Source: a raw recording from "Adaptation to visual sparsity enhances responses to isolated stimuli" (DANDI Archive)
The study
The authors use two-photon imaging of genetically targeted neurons in the optic lobe of living, head-fixed Drosophila viewing light and dark patterns. They ask how motion-vision neurons adapt to stimulus sparsity, that is, whether contrast changes are rare and isolated or dense.

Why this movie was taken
It is one recording of many, collected to compare cell types of the ON (brightening) and OFF (darkening) pathways; it was not chosen for what it shows. L5 lamina neurons (ON pathway) express GCaMP6f (brighter = more calcium) in a female, 2-7 days old; listed genotype w_+;UASGC6f_R21A05AD;R31H09DBD_+. One optical plane. Top: fluorescence, fixed contrast. Bottom: difference from each pixel's clip median (grey none, white brighter, black dimmer). This is the first minute (0 to 59.69 s, 195 frames) of 15 min; 4 raw frames are averaged per frame, about 0.31 s apart at the stated 13 frames/s (the file also carries a conflicting 3). Stimulus identity and times, and scale, are not recorded. Frames are smoothed and background-subtracted; alignment jumps were undone in 11 raw frames; bleaching is uncorrected. Speckle is photon noise, paired black and white edges may be tissue motion, and faint stripes stray stimulus light. The picture may be rotated or mirrored.

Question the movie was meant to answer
Does L5 calcium signal change during the visual stimulation period, and if so when, where and in which direction?

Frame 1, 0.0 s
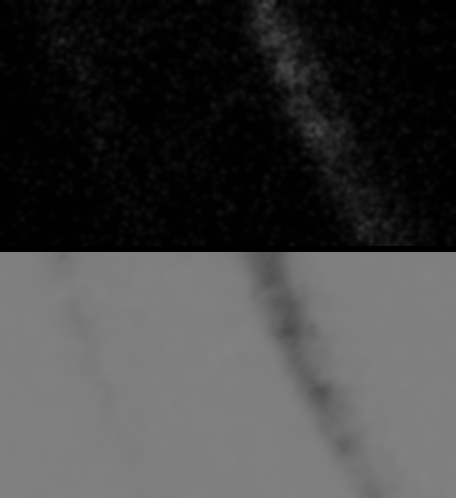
L5 neurons are columnar cells, one per visual column, carrying signals from the lamina into the medulla. From other work, their cell bodies lie in the lamina cortex and their axons arborise in medulla layers M1/M2 and M5. Photoreceptors release histamine, which inhibits L1. L1 in turn releases glutamate, which is thought to inhibit L5 through glutamate-gated chloride channels. Brightening silences L1 and so should release L5 from inhibition, letting it depolarise and take up calcium, which GCaMP6f reports. The experiment asks how this ON response depends on whether contrast changes are rare or dense.

The single plane appears to cut across many neighbouring columns, whose arbors merge into one strong oblique band and a much fainter, roughly parallel one. These are probably two medulla layers, but I cannot say which is which. Calcium in the strong band is below its typical level for this minute: the whole visible stretch is dim and lies under its median, unevenly, with a few deeper patches that may be individual column terminals. The faint band shows a weaker deficit. The lack of a matching bright edge argues against tissue shift. L5 is probably near a low resting level or inhibited by darkness, but without stimulus times these cannot be separated.

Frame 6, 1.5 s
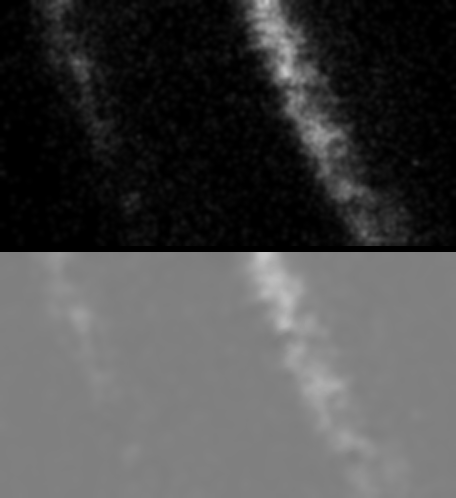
L5 calcium rises across all the visible columns within about a second. The strong band climbs from well below its median at 0 s to roughly its median by 0.6 s and clearly above it by 0.9 s, then gains little up to 1.5 s. GCaMP6f typically rises within one or two hundred milliseconds, so this climb probably follows continuing calcium entry, as expected if L1 is silenced and L5 stays depolarised. The near-synchronous rise suggests widespread brightening, but the stimulus is unknown, and laser light at scan onset could also drive the photoreceptors.

The faint band rises too, passing its median slightly earlier, with a patch already above it at 0.3 s. A simple ramp in laser power would not easily explain that difference, though a focus change remains possible. Both bands hold position, which argues against sideways movement. The gain is patchy and largest toward one end of the strong band, perhaps because columns differ in input or GCaMP level.

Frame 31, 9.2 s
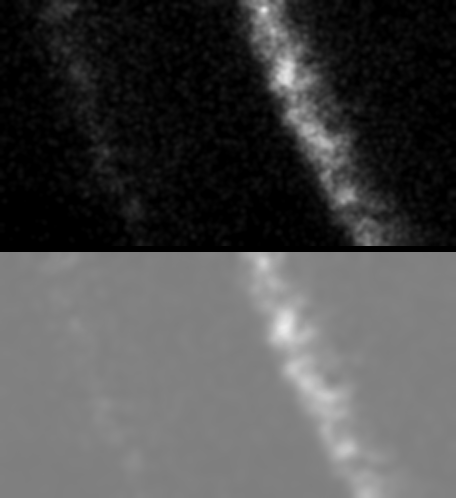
L5 calcium now swings up and down in every visible column about every two seconds. The strong band holds its 1.5 s level to about 2.5 s and drains to slightly below its median by 3.7 s. It then jumps to more than twice its median by 4.6 s, falls to about median at 5.8 s, jumps again by 6.5 s, is near or slightly below median at 8.0 s and is high from 8.3 to 9.2 s. Each climb starts in all columns within the same 0.3 s frame, as expected if a whole-field brightening releases L5 from L1 inhibition everywhere at once. The swings also make laser onset an insufficient explanation for the activity.

Background speckle nearly doubles for about a second with each climb and thins again while L5 is still high, so it is not glow from the band. It is probably stray screen light, which supports an ON response, though stimulus times are unrecorded.

The faint band follows every swing, reaching about 1.8 to 2.1 times its own median and returning to its median or below, with peaks about 0.3 to 0.6 s later. Its dimness hides this in the difference view. Both layers therefore probably report the same visual drive, the faint one a little more slowly.

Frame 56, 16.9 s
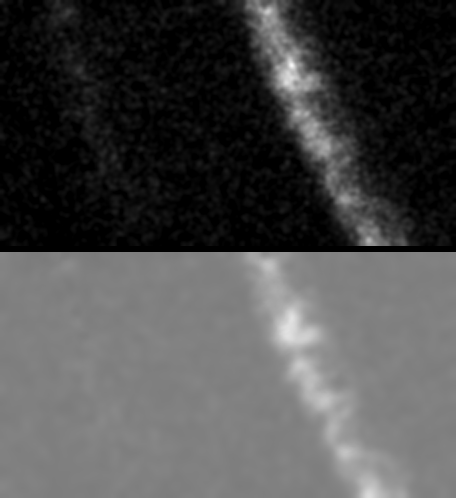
L5 calcium keeps cycling in step across all visible columns, with a regular period of about 2.05 s. The strong band jumps at about 10.3, 12.3, 14.3 and 16.4 s to more than twice its median, and drains to its median or below at about 10, 12, 14.2 and 16 s. Each rise is nearly complete within 0.3 to 0.6 s, as expected if L1 inhibition is withdrawn everywhere together. Calcium then sags by roughly a sixth before falling through the rest of the cycle, so the ON response is partly transient.

Background speckle is heavy for about one second of each cycle and light for the next. It thickens as L5 rises and thins before L5 has drained, which suggests a screen flashing on and off once every two seconds, with L5 high during light. Such light could not explain the much larger gain confined to the band.

At 15.7 s one end sits below median while nearby patches remain above it; movement along the band probably contributes. The faint band shares each cycle, rising to between about 1.4 and 1.9 times its median and dropping below it, so its layer is driven too.

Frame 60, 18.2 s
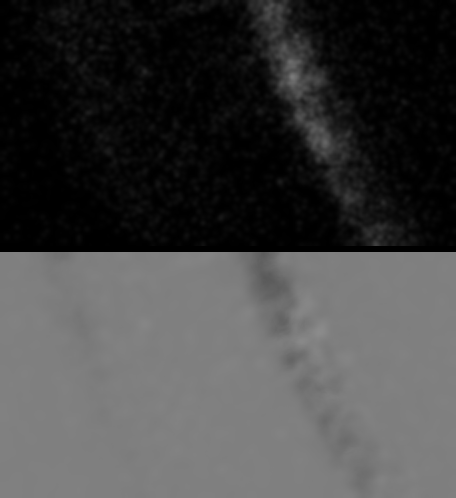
L5 calcium falls in all visible columns over about 1.3 s, in steady steps rather than one drop, from strongly raised at 16.9 s to below median along most of the strong band at 18.2 s, its deepest low since the start. Calcium eases while background speckle is still heavy at 17.2 s and keeps falling after the speckle thins at 17.5 s. This fits a response that sags in maintained light and then drains as L1 resumes glutamate release in the dark, while pumps and GCaMP6f's own decay (half-time about 0.3 s at 20 °C in solution, PMC5138832) draw out the tail.

The columns do not fall together: one end is already slightly below median at 17.5 s, while the brightest patch stays above it until 17.8 s. That patch may simply have started higher, and movement along the band probably contributes. At 18.2 s a weak bright flank beside the deficit suggests slight tissue movement, but the whole band dims.

The faint band falls too, from about 1.5 times its median at 17.2 s to less than half of it at 18.2 s, so its layer loses calcium at least as completely. This is the seventh fall of the two-second rhythm, and the next rise would be due at about 18.5 s.

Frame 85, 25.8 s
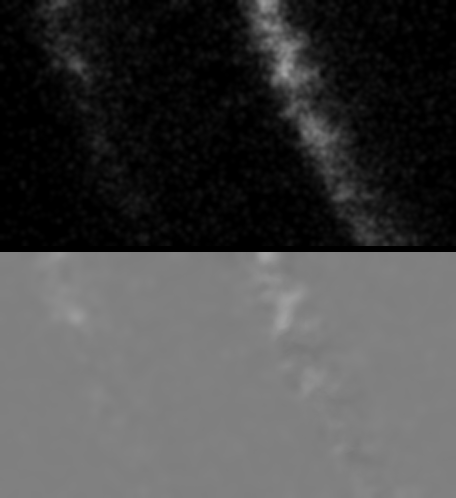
L5 calcium misses the beat that was due at about 18.5 s and stays low for more than five seconds, then recovers over about a second. The strong band settles at about a third of its median by 19 s and stays there in all visible columns through 24.3 s, with background speckle thin throughout, so the flashes have probably stopped on a dark or unchanging screen. The level matches that at 0 s, so calcium pumps have probably returned L5 to its baseline and the swings were a driven state. Both bands sit slightly displaced during the pause, but the loss of two thirds of the signal follows the band and is far too large for movement.

The faint band falls even further, to about a quarter of its median, so its layer shares the pause.

Between 24.6 and 25.5 s calcium rises in both bands. This climb is slower than those of the flashes, reaches only about the median in the strong band and comes with little extra speckle, so a small or dim feature, not a whole-field flash, is more likely. The faint band responds more, to nearly twice its median with a distinct bright patch, so its columns may weight this weak drive more heavily, though focus could contribute.

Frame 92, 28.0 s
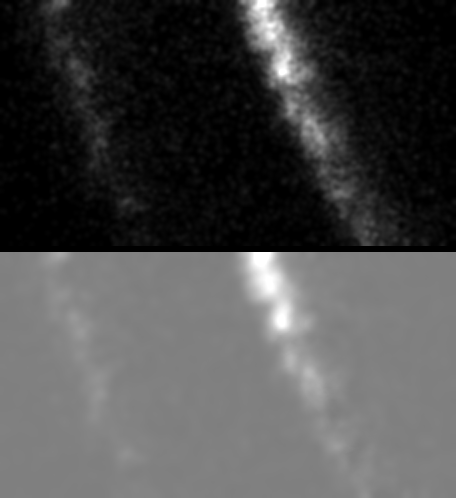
L5 calcium holds at a modest level for about two seconds, then jumps in a single step. From 25.8 to 27.7 s the strong band stays slightly and patchily above its median, so L5 has left its low state but is only weakly driven. Between 27.7 and 28.0 s calcium surges, within about 0.3 s, which GCaMP6f can follow if many channels open together. Sudden withdrawal of L1 inhibition by brightening would do this. With no dark flank, sideways movement is unlikely.

The surge is steeply graded: strongest in columns at one end, about 2.7 times their median, and barely above median at the other. The flash responses of the first 17 s began in all columns together, so this gradient is new. Those columns may view a brighter part of the stimulus or simply lead. Background speckle is not clearly heavier, unlike during the flashes, so the whole screen probably did not brighten.

The faint band fades after 25.5 s but stays at about 1.3 to 1.7 times its median, then steps up to about twice it by 27.7 s, mostly toward the leading end, and further at 28.0 s. Its layer therefore shares the surge, starting with it or slightly before.

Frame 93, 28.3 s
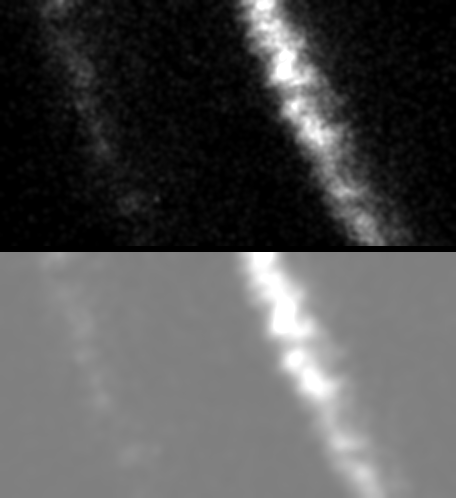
The L5 calcium surge now reaches every visible column of the strong band. Between 28.0 and 28.3 s, the middle columns climb to nearly the level of those that led, and the far end goes from barely above its median to clearly raised. The leading columns stay high, with the display close to its ceiling there, so any further gain is hard to judge. The steep gradient at 28.0 s was therefore partly a matter of timing, not only of GCaMP content or stimulus strength, though the far end is still weaker in absolute terms.

Because neighbouring columns process neighbouring points in space (PMC5991427), a bright edge sweeping across the eye could lift L1 inhibition column by column. Equally, one widespread brightening could cross threshold sooner in strongly driven columns, and 0.3 s averaging cannot separate these.

The band widens slightly but shows no dark flank, which argues against sideways movement. The faint band looks only mildly raised, but relative to its own dim level it stands at about 2.4 times its median, against about three times in the strong band. Calcium entry in its layer is therefore probably not much weaker in proportion.

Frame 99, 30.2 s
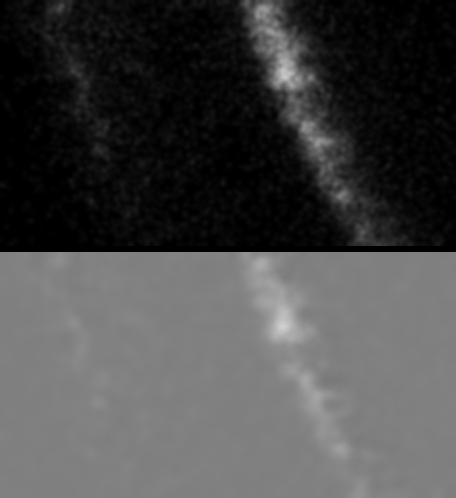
L5 calcium completes its wave along the columns and then drains away over about 1.6 s. At 28.6 s the far end of the strong band reaches its peak, with a bright patch in its last columns, just as the columns that led begin to dim slightly. The rise takes about 0.4 s to pass from one end to the other, which strengthens the case for a real delay between columns, as a moving bright edge could produce, although slower activation of weakly driven columns is still possible.

From 28.9 s all columns decline together in small steps. By 30.2 s they are only modestly above median, with the usual strong patch highest. GCaMP6f alone usually decays faster than this, so calcium clearance or weakening residual entry probably sets the pace. L1 inhibition may be returning gradually, or L5 may be adapting to maintained light; background speckle thins only gradually, without the abrupt drop that ended each flash, so sudden darkening is not supported.

The faint band falls over the same interval, from about 2.6 times its median at 28.6 s to about 1.3 times at 30.2 s, so its layer shares the decline in proportion.

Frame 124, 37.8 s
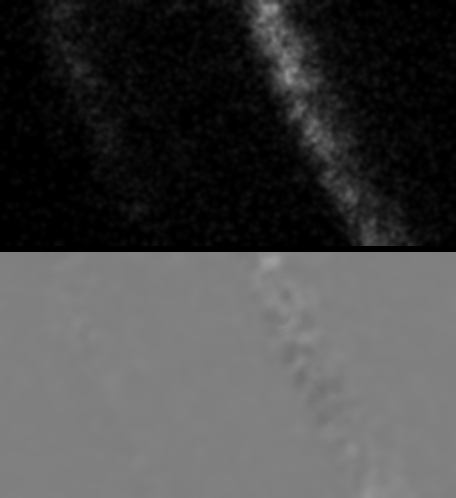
L5 calcium finishes draining after the surge, stays low for at least four seconds, then begins to recover. From 31.1 to 31.7 s paired bright and dark edges along both bands show a brief sideways displacement, so the difference signal there cannot be read as calcium. Following the band itself, its brightness keeps falling smoothly through the shift. From 32.6 to 36.6 s the tissue is back across the band, though still slightly shifted along it, and all visible columns lie below median. L1 inhibition has probably returned, or steady light no longer drives L5. The signal settles at about 55 to 60% of median, clearly above the third of median seen around 20 s, so L5 may keep a weak drive here. A second sustained low after a burst of activity suggests alternating active and quiet stimulus periods, but two examples do not establish this.

Between 36.6 and 37.8 s calcium climbs to about median, slightly above it at both ends and still patchily below in the middle. This weak, uneven rise resembles the recovery at 25.5 s more than the 28.0 s surge. The faint band follows in proportion, from about half its median to about median.

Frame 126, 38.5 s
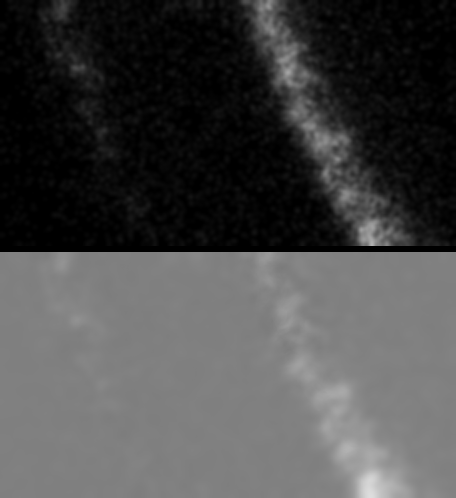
L5 calcium turns its hesitant recovery into a clear rise within about 0.6 s, starting from the end that responded last at 28.0 to 28.6 s. At 38.2 s the last columns of that end are already raised while the rest of the strong band is near its median. By 38.5 s they stand at about three times their median, with a smooth gradient down to barely raised columns at the opposite end. This is the kind of rise expected if brightening again withdraws L1 inhibition, now reaching the columns in the reverse order, as a bright feature entering from the other side could do. No dark flank accompanies it, so sideways movement is unlikely, and slightly heavier background speckle weakly hints at a brighter screen.

The columns that gain most were among the dimmest of the band at 37.8 s and lagged at 28.0 s, so neither GCaMP content nor a fixed difference in sensitivity explains the gradient. Earlier visual input is more likely. The faint band rises too, to about one and a half times its median, with its largest gain toward the opposite end.

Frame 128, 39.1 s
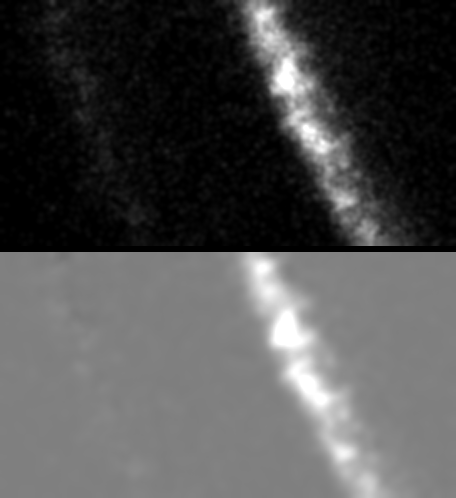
L5 calcium surges along the strong band in column order over about 0.6 s. At 38.5 s the columns at one end are the most raised. By 38.8 s the surge has spread through the middle columns while the far end stays near its median. By 39.1 s the far end is strongly raised, the brightest patch lies in that half, and the columns that began the rise are dimming. The order is the reverse of the 28.0 s surge.

Because the leaders decline as the last columns climb, and because the same columns that now lead came last at 28.0 s, differences in response strength or sensitivity explain this poorly. A bright edge or bar probably crosses the eye, now in the opposite direction, lifting L1 inhibition column by column, though the stimulus is unrecorded.

The faint band as a whole slips from about 1.5 to 1.2 times its median during the surge, but its dim columns near the leading end brighten steadily while those near the far end fade. Its layer may therefore be joining the wave from the same end, with a delay. Small shifts in its texture suggest slight tissue movement, too little to explain the strong band's gain.

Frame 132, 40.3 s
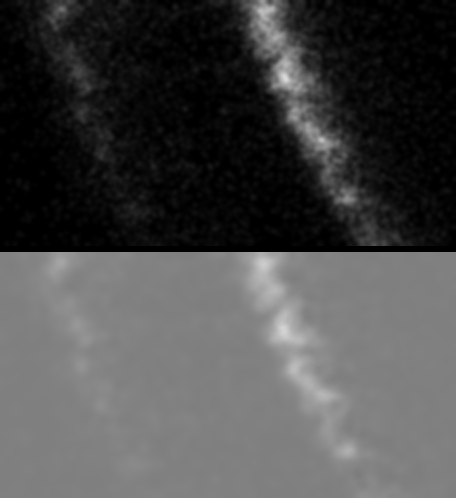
L5 calcium finishes its wave and drains from the strong band in the order it arrived. The last columns reach their highest level at 39.4 s, while those that led have already fallen well below their peak. By 40.3 s the leading end is close to its median and the far end remains moderately raised. A decline that follows the same order supports a bright feature passing across the eye, with L1 inhibition returning column by column. Most of the fall comes by about 39.7 s and then slows, probably because calcium clearance and GCaMP6f decay leave a tail, or because weak calcium entry continues.

The faint band now shows the wave too, climbing from about 1.2 times its median at 39.1 s to about 2.5 times at 39.7 s. Its columns near the leading end peak at 39.4 s and those near the far end at 39.7 s, about 0.3 to 0.6 s after the strong band's. The same order in both layers argues against a focus shift. The faint layer then stays at more than twice its median at 40.3 s while the strong band drains, so it probably loses calcium more slowly. It began with the 28.0 s surge or slightly before, so its delay is not fixed.

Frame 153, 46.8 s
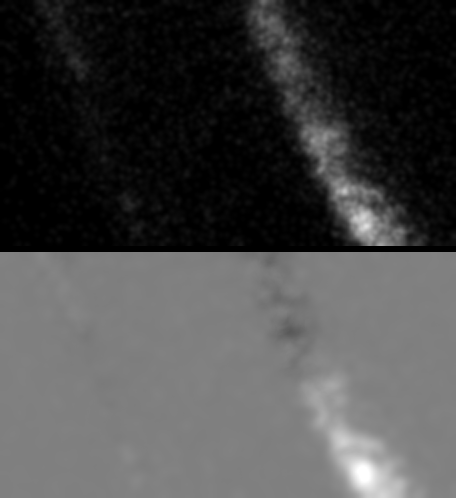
L5 calcium drains to a third sustained low, then surges again, starting with the columns that led at 38.5 s. Between 40.3 and 43.7 s the strong band falls gradually, passing its median at about 43 s with its early-leading half ahead, and by 44.6–45.5 s all visible columns are at about half their median. This tail lasts seconds, far longer than GCaMP6f decay, so calcium entry probably tapers as L1 inhibition returns or as L5 adapts to steady light.

At 46.2 s all columns lift slightly together, and then one end breaks away. By 46.8 s that leading end is near the display ceiling and the middle columns are moderately raised, while the far end stays patchily below median. The columns now brightest were among the dimmest at 45.5 s, so GCaMP content cannot explain the gradient. A bright feature entering the eye from the same side again is likely, though one frame cannot show whether the wave will spread.

The faint band stays at about twice its median until 42 s, falls to less than half by 44.6 s, and recovers to about median by 46.8 s, most strongly in proportion near the leading end, so its layer probably shares the onset.

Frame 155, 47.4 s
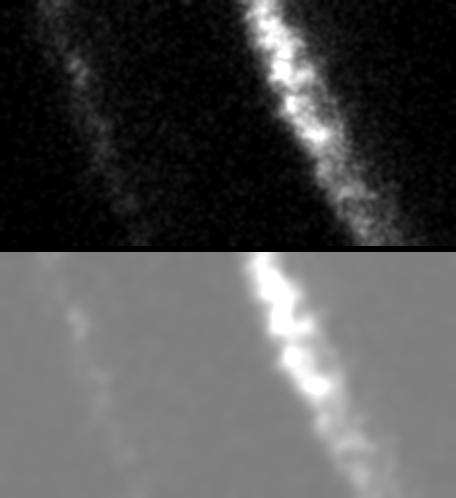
The L5 calcium surge does spread, crossing all the visible columns in about 0.7 s, in the same order as at 39.1 s and the reverse of that at 28.0 s. At 46.8 s the leading columns were brightest and the far half was still partly in deficit. By 47.1 s the middle columns peak, and by 47.4 s the far end is at the display ceiling while the leaders have fallen to modestly raised. Peaks handed along strengthen the case for a bright edge or bar crossing the eye and lifting L1 inhibition column by column. The leaders' quick fall suggests a passing feature or a transient L5 response.

The gain is similar on both flanks of the band, and no dark flank suggests sideways movement.

The faint band rises in the same order: near the leading end by 47.1 s, then in the middle and toward the far end by 47.4 s. It reaches about 2.6 times its median, against three times in the strong band, so its layer shares the wave almost fully in proportion, which a focus change would not easily imitate.

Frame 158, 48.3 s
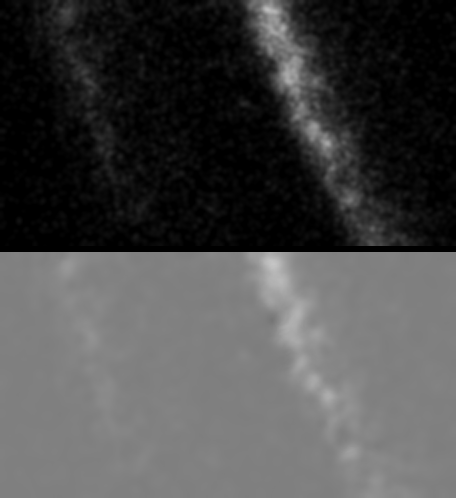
L5 calcium drains from the whole strong band over about 0.9 s, now that the wave has passed the last columns. The far half falls from the display ceiling at 47.4 s to moderately raised by 48.0 s and only modestly above median at 48.3 s, while the columns that led slip from modestly raised to near median. Roughly halving within a few tenths of a second is close to what GCaMP6f and calcium clearance allow, so calcium entry has probably been largely shut off, as L1 inhibition returns behind a passing bright feature or L5's response proves transient. The far columns stay highest, matching their later peak, as after the 39.4 s wave.

The faint band stays mildly raised while the strong band loses most of its gain, so its layer may clear calcium more slowly. However, patches in both bands are slightly displaced by 48.3 s, so small tissue movement makes fine comparisons there unreliable.

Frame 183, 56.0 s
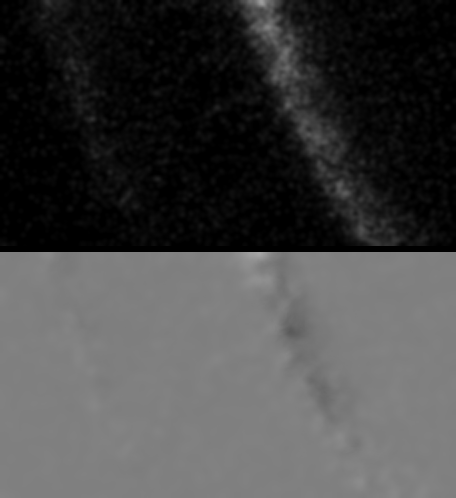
L5 calcium drains more slowly for about a second and a half, then sinks to a fourth sustained low and begins a weak recovery. The strong band's average eases only from about 1.5 to 1.2 times its median between 48.3 and 49.5 s, so some calcium entry probably continued after the wave, and my earlier inference that it was largely shut off was premature. Some columns in the early-leading half look as bright as at 48.3 s or brighter, but the tissue shifts along the band over the same frames, with paired bright and dark patches, so those local gains cannot be read as calcium.

By 50.8 s the band is slightly below median, and at 52.3–53.5 s all visible columns are in deficit at about half their median, as expected if L1 inhibition returns or L5 stops responding to steady light. The faint band falls as far, to half its median or less. Another low after a wave supports alternating driven and quiet periods.

From 53.8 s the deficit eases, and by 56.0 s the early-leading end is about at median while the middle stays low. Background speckle thickens, weakly hinting at a brighter screen. The far end's apparent gain has a dark flank, so sideways movement probably contributes there.

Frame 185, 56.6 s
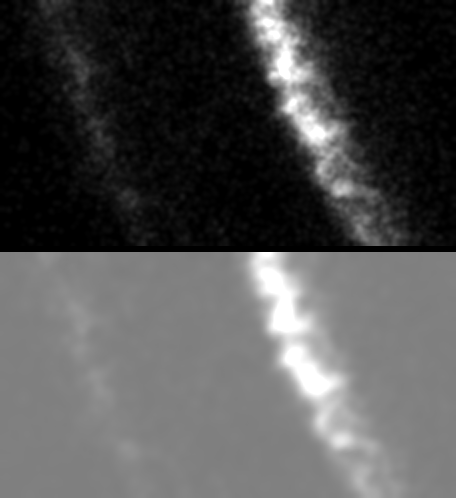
L5 calcium surges for a fourth time, now from the end that led at 28.0 s and came last at 39.1 and 47.4 s. That end of the strong band nears the display ceiling at 56.3 s while the middle is moderately raised and the opposite end is barely above its median. By 56.6 s the middle columns have reached the ceiling too, and the opposite end is clearly but less strongly raised. The order has therefore reversed again. A bright feature probably crosses the eye in the opposite direction to the last two, lifting L1 inhibition column by column. Two orders in the same columns are hard to explain by fixed differences in GCaMP content, sensitivity or response speed. The leaders have not visibly dimmed, so one brightening that drives them harder is still possible for this surge alone. The four surges began roughly 8–11 s apart, hinting at a repeated but not strictly regular stimulus.

No dark flank suggests sideways movement. The faint band rises in the same order, along most of its length by 56.3 s and at its last end by 56.6 s, to about 2.4 times its median. This fits a shared response with little delay here, unlike at 39.7 s.

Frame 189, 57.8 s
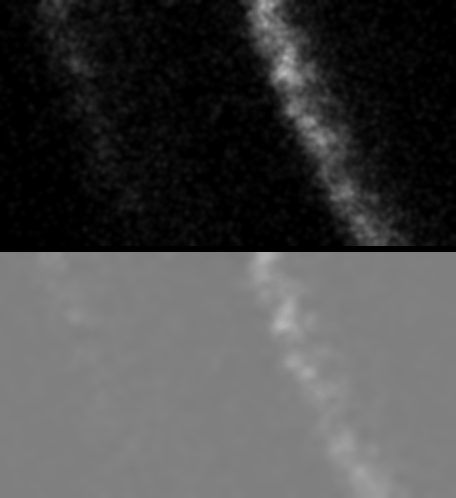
The fourth L5 calcium wave reaches the last visible columns, then drains from the whole strong band within about a second. Between 56.6 and 56.9 s the far end climbs from modestly raised to nearly the display ceiling, while the columns that led already fall well below their peak. This makes a single widespread brightening, still possible at 56.6 s, less likely: a bright feature probably crosses the eye again, lifting L1 inhibition column by column.

From 57.2 s all columns decline together, the far end staying among the highest at first. By 57.8 s they are modestly and patchily above median, so calcium entry has probably fallen sharply, whether through returning L1 inhibition or a transient L5 response. Some weak entry may persist, as after the previous wave.

The faint band fades over the same second to near its median, keeping only a slight gain toward the leading end. Here its decline roughly matches the strong band's, which weakens my 48.3 s suggestion that its layer clears calcium more slowly.

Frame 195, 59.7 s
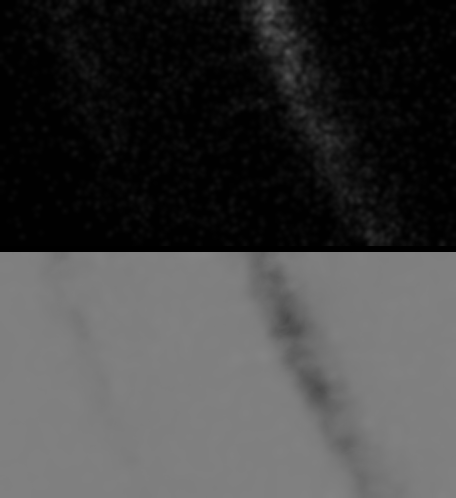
L5 calcium drains to a fifth sustained-looking low, and faster than after the earlier waves. The strong band is near its median at 58.2 s, mostly below it by 58.5 s and in deficit in all visible columns by 58.8 s, about two seconds after the wave reached its last columns. The deficit deepens until 59.4 s to about 40% of median and then changes little, so calcium is probably near its floor. The band took only about 1.3 s to fall below median, against about 2.2 s after the 28.6 s peak and about three to four seconds after the 39.4 and 47.4 s waves. Clearance and GCaMP6f decay therefore cannot have set the slower pace; residual entry probably prolonged it. The two quicker drains both follow waves that started from this same end, so what remains on the screen after each direction may differ. Here L1 inhibition perhaps returns more fully, so the weak persistent entry I suggested at 57.8 s did not last.

The faint band falls as far, to about a third of its median. Paired edges at 58.2–58.5 s suggest slight movement, but the later loss spans the whole band without a bright flank. L5 calcium clearly rises and falls repeatedly this minute; without stimulus times, linking that to brightening remains an inference.

